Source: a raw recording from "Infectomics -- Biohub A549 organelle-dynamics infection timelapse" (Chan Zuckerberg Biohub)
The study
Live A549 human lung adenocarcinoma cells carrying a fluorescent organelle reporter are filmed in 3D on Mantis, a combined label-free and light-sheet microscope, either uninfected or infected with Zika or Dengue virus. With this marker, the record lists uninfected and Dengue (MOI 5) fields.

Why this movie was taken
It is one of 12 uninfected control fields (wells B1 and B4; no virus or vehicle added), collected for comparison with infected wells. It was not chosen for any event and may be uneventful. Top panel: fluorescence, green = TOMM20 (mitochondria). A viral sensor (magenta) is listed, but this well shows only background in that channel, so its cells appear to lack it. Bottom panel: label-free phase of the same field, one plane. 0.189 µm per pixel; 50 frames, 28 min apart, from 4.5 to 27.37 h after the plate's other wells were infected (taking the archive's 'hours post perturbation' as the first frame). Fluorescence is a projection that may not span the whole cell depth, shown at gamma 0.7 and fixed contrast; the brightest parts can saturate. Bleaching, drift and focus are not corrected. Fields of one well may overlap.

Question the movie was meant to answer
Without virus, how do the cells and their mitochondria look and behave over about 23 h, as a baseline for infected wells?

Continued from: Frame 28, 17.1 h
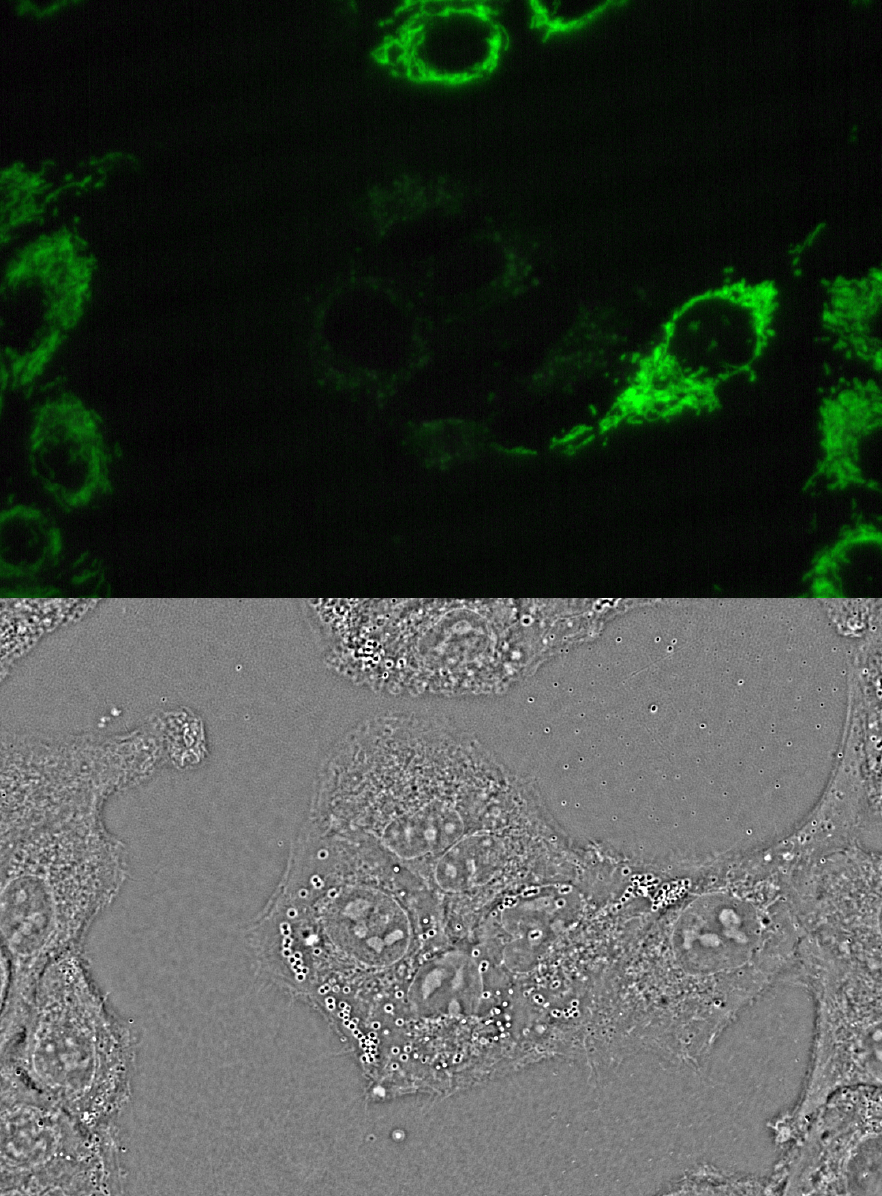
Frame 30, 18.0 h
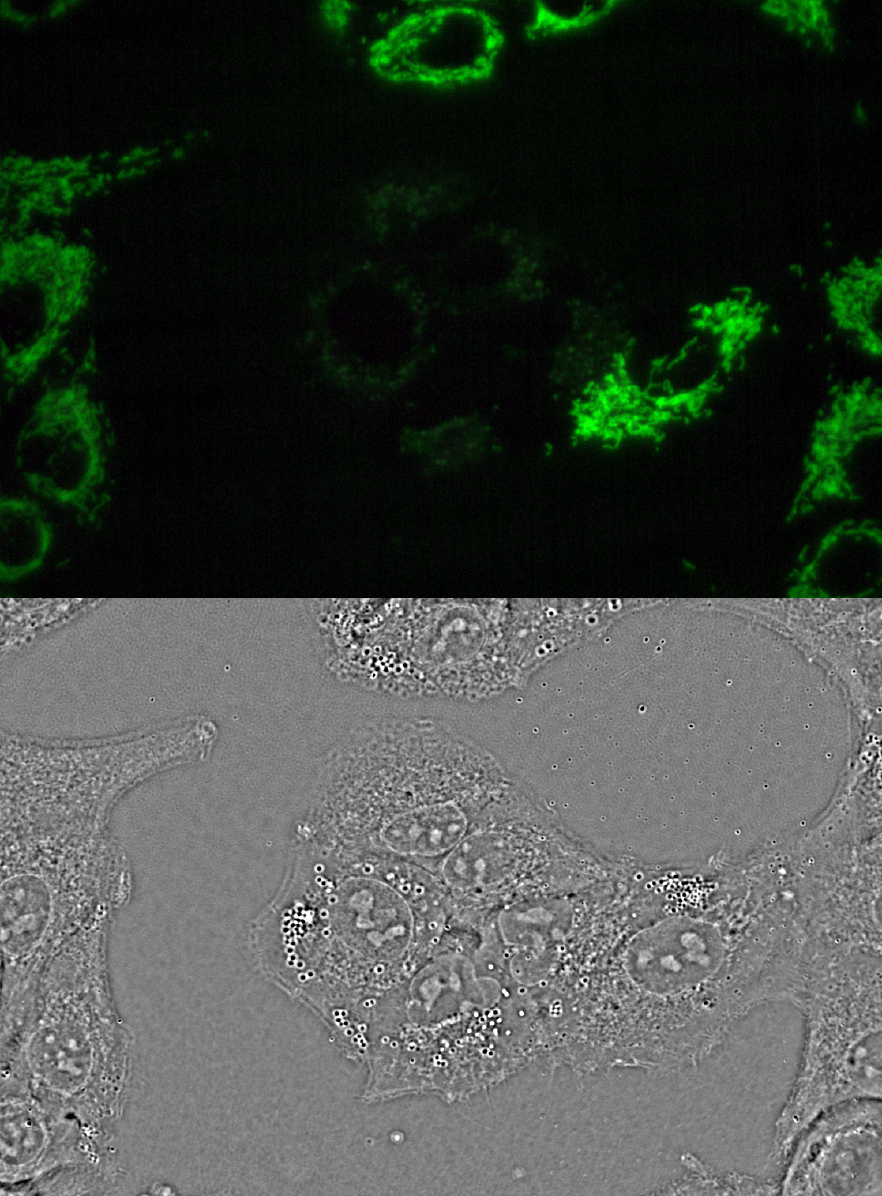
The bright neighbour withdraws its mitochondria from the island's lower flank while its cell body keeps moving toward the island. The file shortens by 17.6 h, and by 18.0 h only a small piece lies ahead of the main network. No comparably bright mitochondria remain in the dim lower island cell, which further favours a transient process over transfer. The advancing nucleus now separates two dense mitochondrial masses, joined along one side, with a few filaments crossing over or under it. Many mitochondria look shorter and curlier, probably because they are no longer drawn along aligned microtubules, although added fission is possible.

The upper-left cell's ruffled lobe settles into a smoother, tapering process, and separate mitochondria now reach almost to its tip. That strengthens the sequence of actin-led extension followed by mitochondrial supply.

In the island, the left cell's granules cluster at its outer flank, again showing mobility. The lower cell broadens its free edge, while its nuclear outline becomes more lobed.

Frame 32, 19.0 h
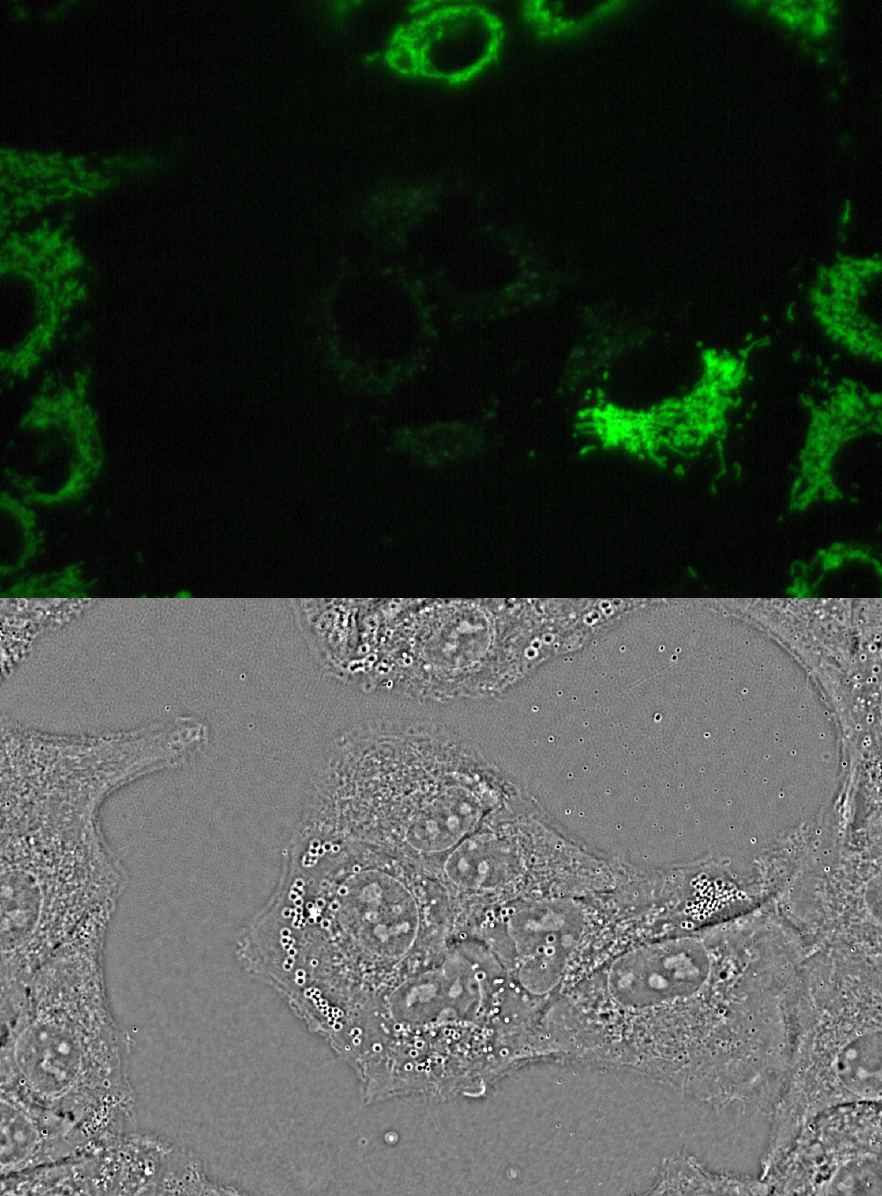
The bright neighbour has stopped pushing mainly toward the island and now spreads into the open bay on its far, lower side. A folded, rounded ruffle rises there at 18.5 h, and by 19.0 h a broad, thin lamella has filled much of the bay toward the cells beyond. Long mitochondrial filaments already trail into it, repeating the order of actin-led protrusion followed by microtubule-based supply.

The rest of its network redistributes: the two masses flanking the nucleus merge into a crescent on the lamella side, and filaments crossing the nucleus disappear. Along the nucleus's opposite side, a sharp boundary now separates it from a granule-packed strip without bright mitochondria. That strip is probably an extension of a dim island cell, although a fold in the neighbour is possible.

The left island cell's clustered granules spread into an arc along its outer border. The upper-left cell's process persists while mitochondria near its tip fade, through withdrawal or focus.

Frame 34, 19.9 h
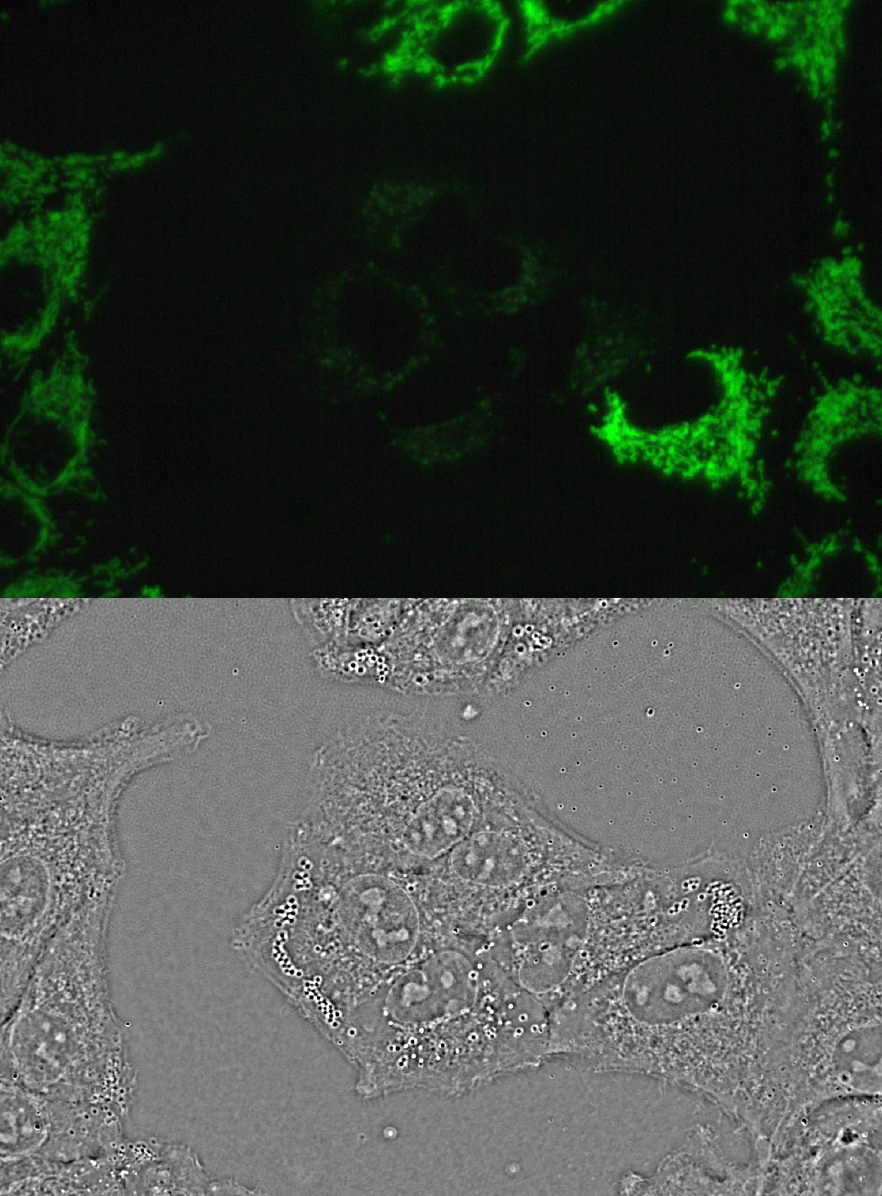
The bright neighbour consolidates its new lamella. Its front now runs into the cells beyond, leaving a concave free edge that suggests tension between attachments, and granular cytoplasm fills what was a thin sheet. The long mitochondrial filaments there are gone by 19.4 h. By 19.9 h the crescent cups the nucleus more deeply, with many short, curled pieces and one cluster still pointing into the lamella. Recoil off aligned microtubules, fission or both could explain the shortening.

The sharp boundary beside its nucleus fades by 19.9 h, probably as an overlapping or folded edge flattens. The granule-packed strip still lacks bright mitochondria and appears continuous with the nearest dim island cell, favouring that owner over a fold.

An upper neighbour's compact mitochondrial ring opens into branching filaments after 19.4 h, so this arrangement is reversible without virus. To the upper right, separate mitochondria form a file along a cell margin, probably following microtubules. Mitochondria again reach near the left process's tip, making defocus a likelier cause of their earlier fading.

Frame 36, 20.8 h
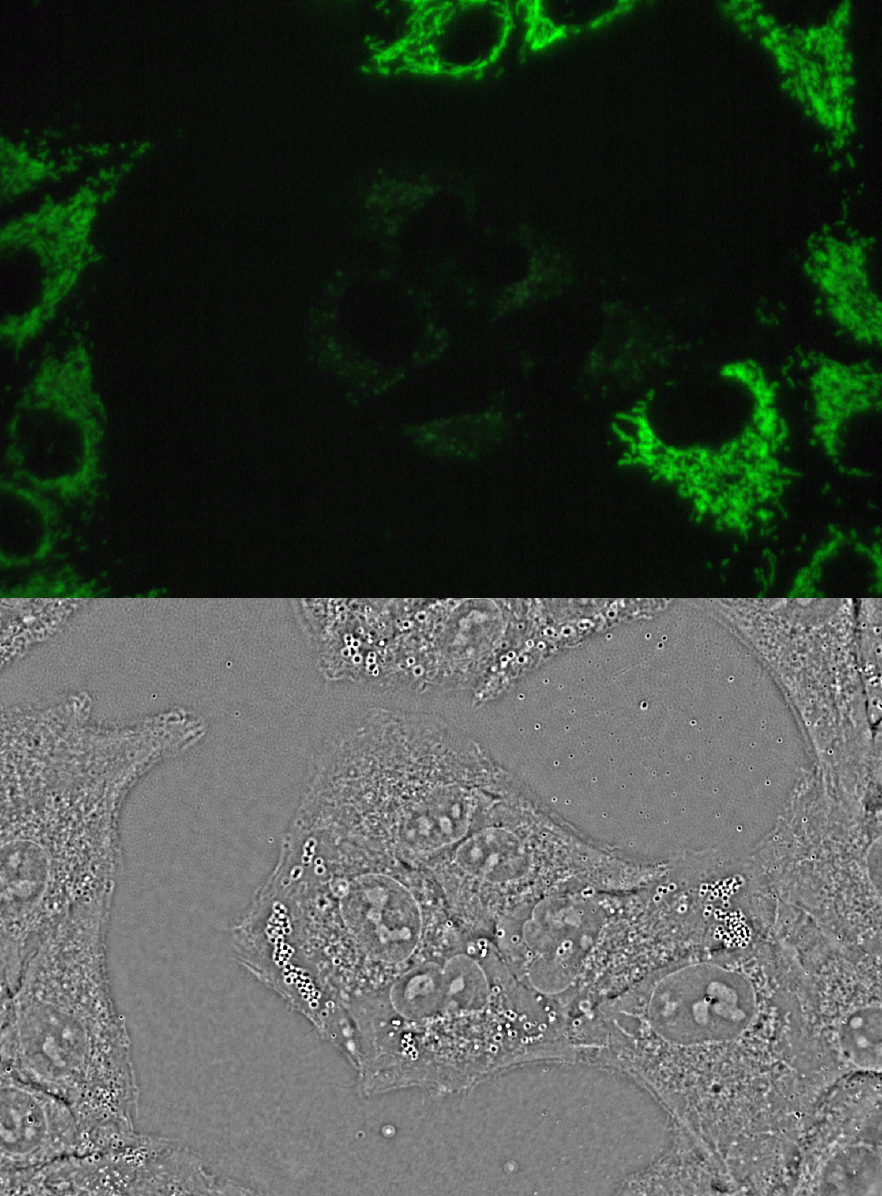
The bright neighbour now shifts its cell body into the lamella it built, reversing its earlier advance toward the island. Its nucleus moves roughly 5 µm away from the island, and the mitochondrial mass widens into the lamella. At 20.4 h the side nearest the island is a dense, drawn-out bundle with aligned filaments; by 20.8 h it has loosened into short branches pointing back toward the island. Changing microtubule tracks probably explain this better than wholesale fragmentation, since many pieces remain elongated.

The notch between the neighbour and the lower island cell smooths into one shallow arc with fine streaks along it. This suggests actin bundles under tension near the contact, although actin and junctions are unlabelled.

In the lower island cell, the nuclear cleft deepens until the lobes resemble two nuclei. No division occurred, so lobing or tilt is likelier.

The upper-right cell's file of marginal mitochondria disperses, leaving only scattered pieces, so that arrangement was also transient. A left neighbour's rounded ruffle appears at 20.4 h and collapses to a small point by 20.8 h.

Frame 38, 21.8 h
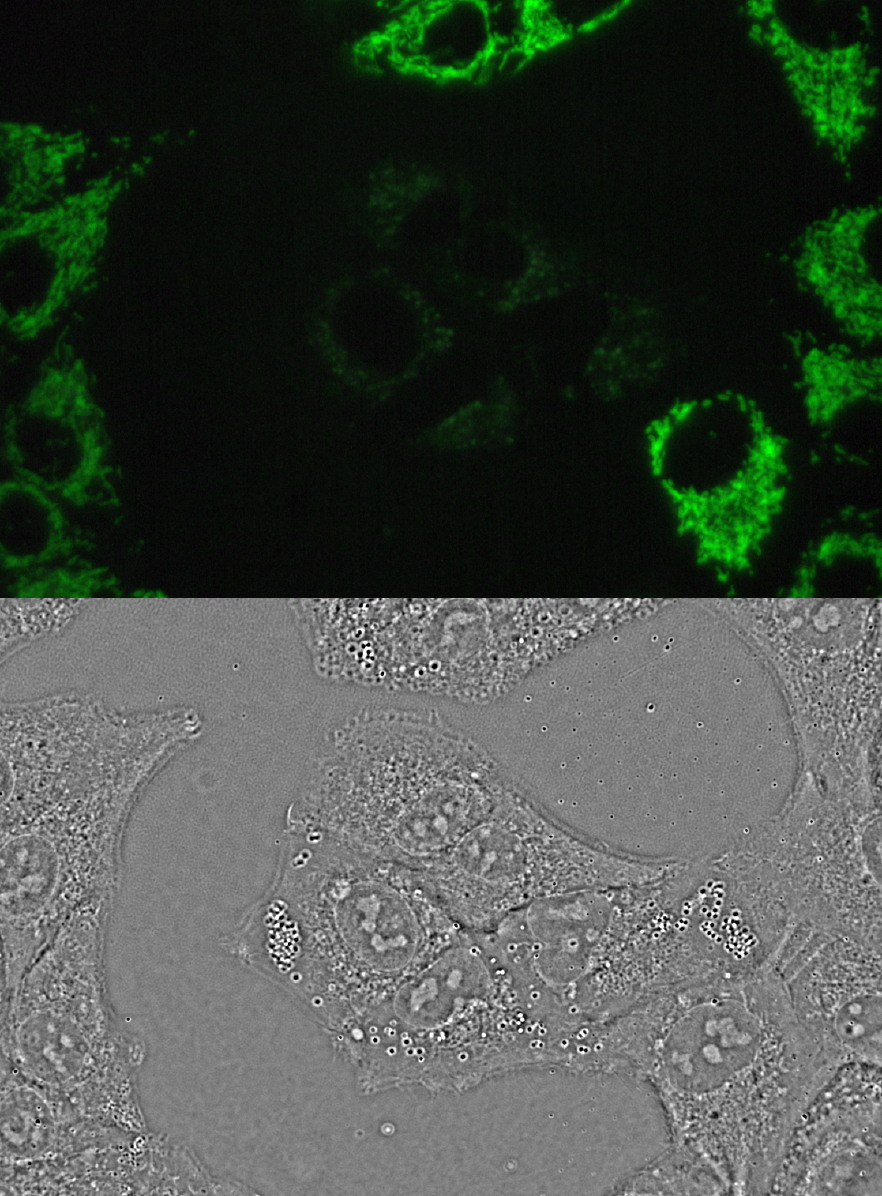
The bright neighbour keeps moving its cell body away from the island, and its mitochondria rearrange around the travelling nucleus. The nucleus shifts roughly another 7 µm into the lamella. Two slender mitochondrial arms curve around its island-facing side by 21.3 h, and by 21.8 h mostly short pieces nearly close the ring. The main mass packs into a taper ahead of the nucleus, while the branches pointing toward the island are gone. Actomyosin and microtubule motors probably move nucleus and organelles together; the short pieces may reflect local fission or filaments broken up by the projection. The cell still appears attached to the island at a narrower corner.

The lower island cell's nuclear cleft is largely gone, supporting a reversible fold or tilt rather than two nuclei. Its granules spread along the free border, while the left cell's condense into a compact cluster.

The upper neighbours' pointed margin fills into a broad, ruffled lamella between 21.3 and 21.8 h, with mitochondrial branches reaching toward its base.

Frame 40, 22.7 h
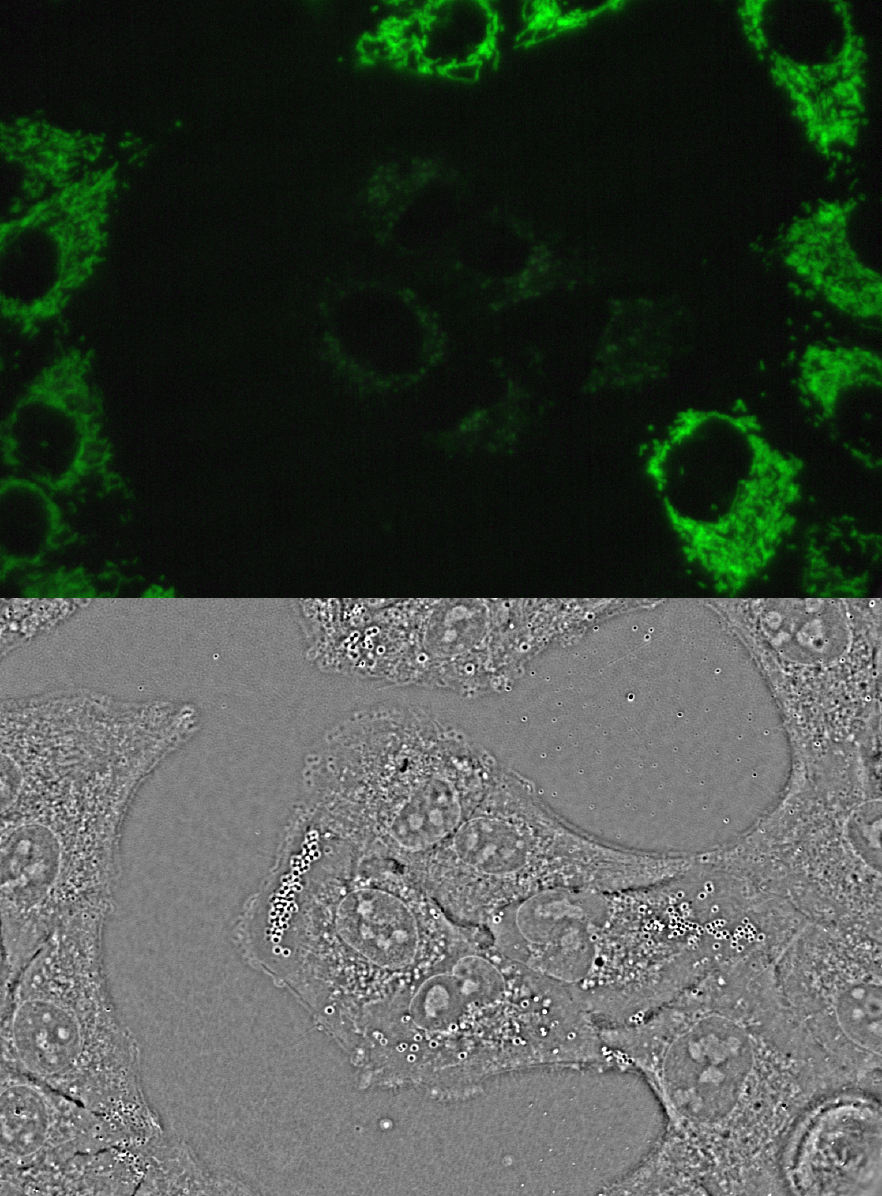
A lower-right neighbour is probably entering mitosis. Its curved margin begins to draw in by 22.2 h, and by 22.7 h it is nearly spherical, with sparse TOMM20-labelled mitochondria around a dark centre. Rising cortical tension would explain this rounding, but its textured interior does not clearly resolve chromosomes or a spindle.

The bright neighbour's nucleus shifts a few more micrometres away from the island. A thin mitochondrial strand now bridges its island-facing side, with short pieces beside it, while most of the network stays ahead. The reappearance of continuous strands argues against progressive fragmentation.

The left island cell's compact granules unpack into a file along its outer border as a smooth lamella fills in the formerly pointed edge there, and the right cell's clusters also loosen. The lower cell's nucleus is deeply two-lobed again without dividing, confirming that its outline varies. Boundaries between island cells sharpen, perhaps as margins lift or ruffle, although focus could contribute.

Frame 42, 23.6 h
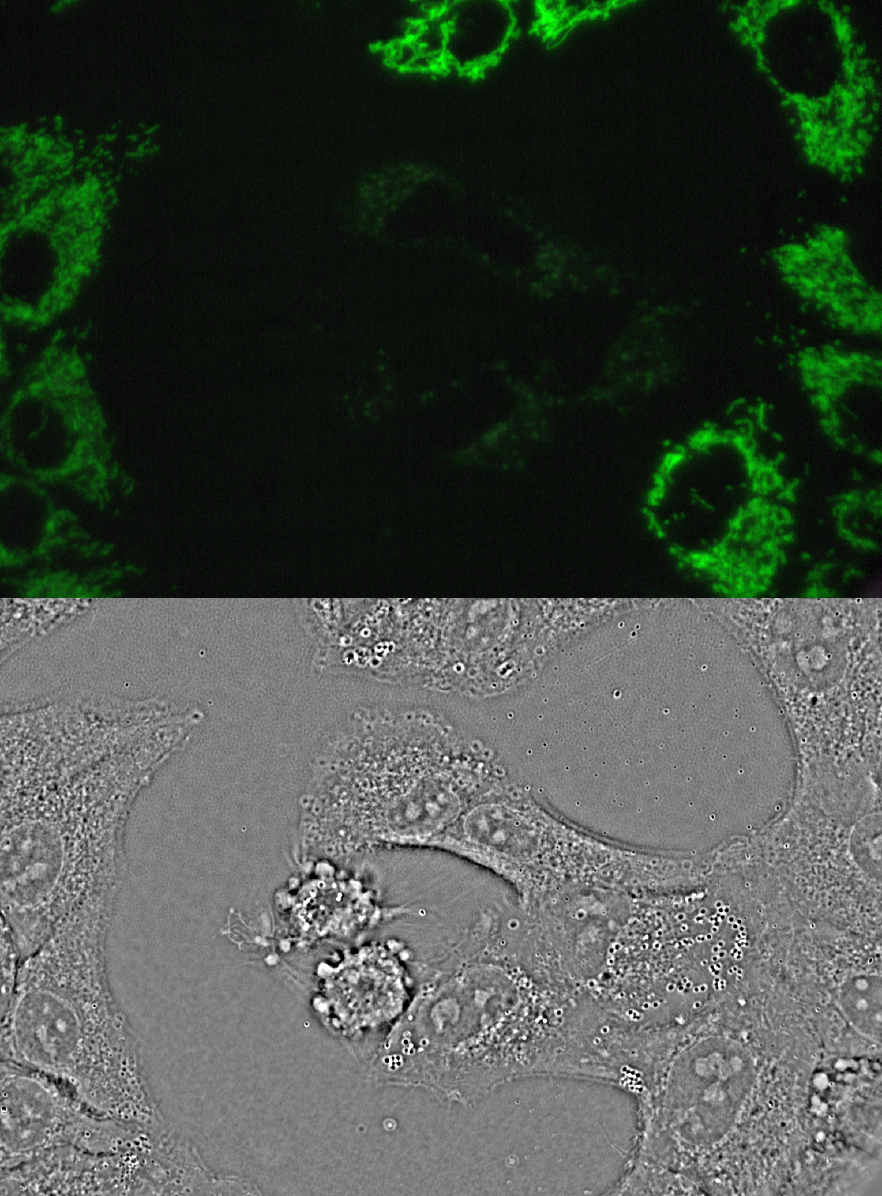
The island's left cell divides, making six cells. It was flat at 22.7 h and a sphere by 23.2 h, held by radial retraction fibres, and by 23.6 h it is two separate daughters. Both daughters bleb heavily, and vesicle-like fragments remain on the fibres outside the outer one. Blebbing is common in late cytokinesis, when actomyosin pressure strains a weakly attached cortex. Early death cannot be excluded until they respread. The trio's last division comes about 11 h after the upper cell's, weakening my idea that sisterhood matched their cycles.

Rounding opens a gap, and the upper cells' exposed border pulls into a taut arc, suggesting the dividing cell had been bracing them.

The lower-right neighbour's rounding is confirmed as mitotic: two smooth, compact bodies with mitochondria lie together at 23.2 h. By 23.6 h the lower one flattens, while the upper one keeps a sharp edge lined with bright vesicles, or perhaps small blebs, as its mitochondria circle a dark centre.

The right island cell's granules disperse into a peripheral arc. The bright neighbour's nucleus moves about 3 µm farther from the island by 23.2 h, then nearly stalls, while curled filaments extend back toward the island, so that polarity is again reversible.

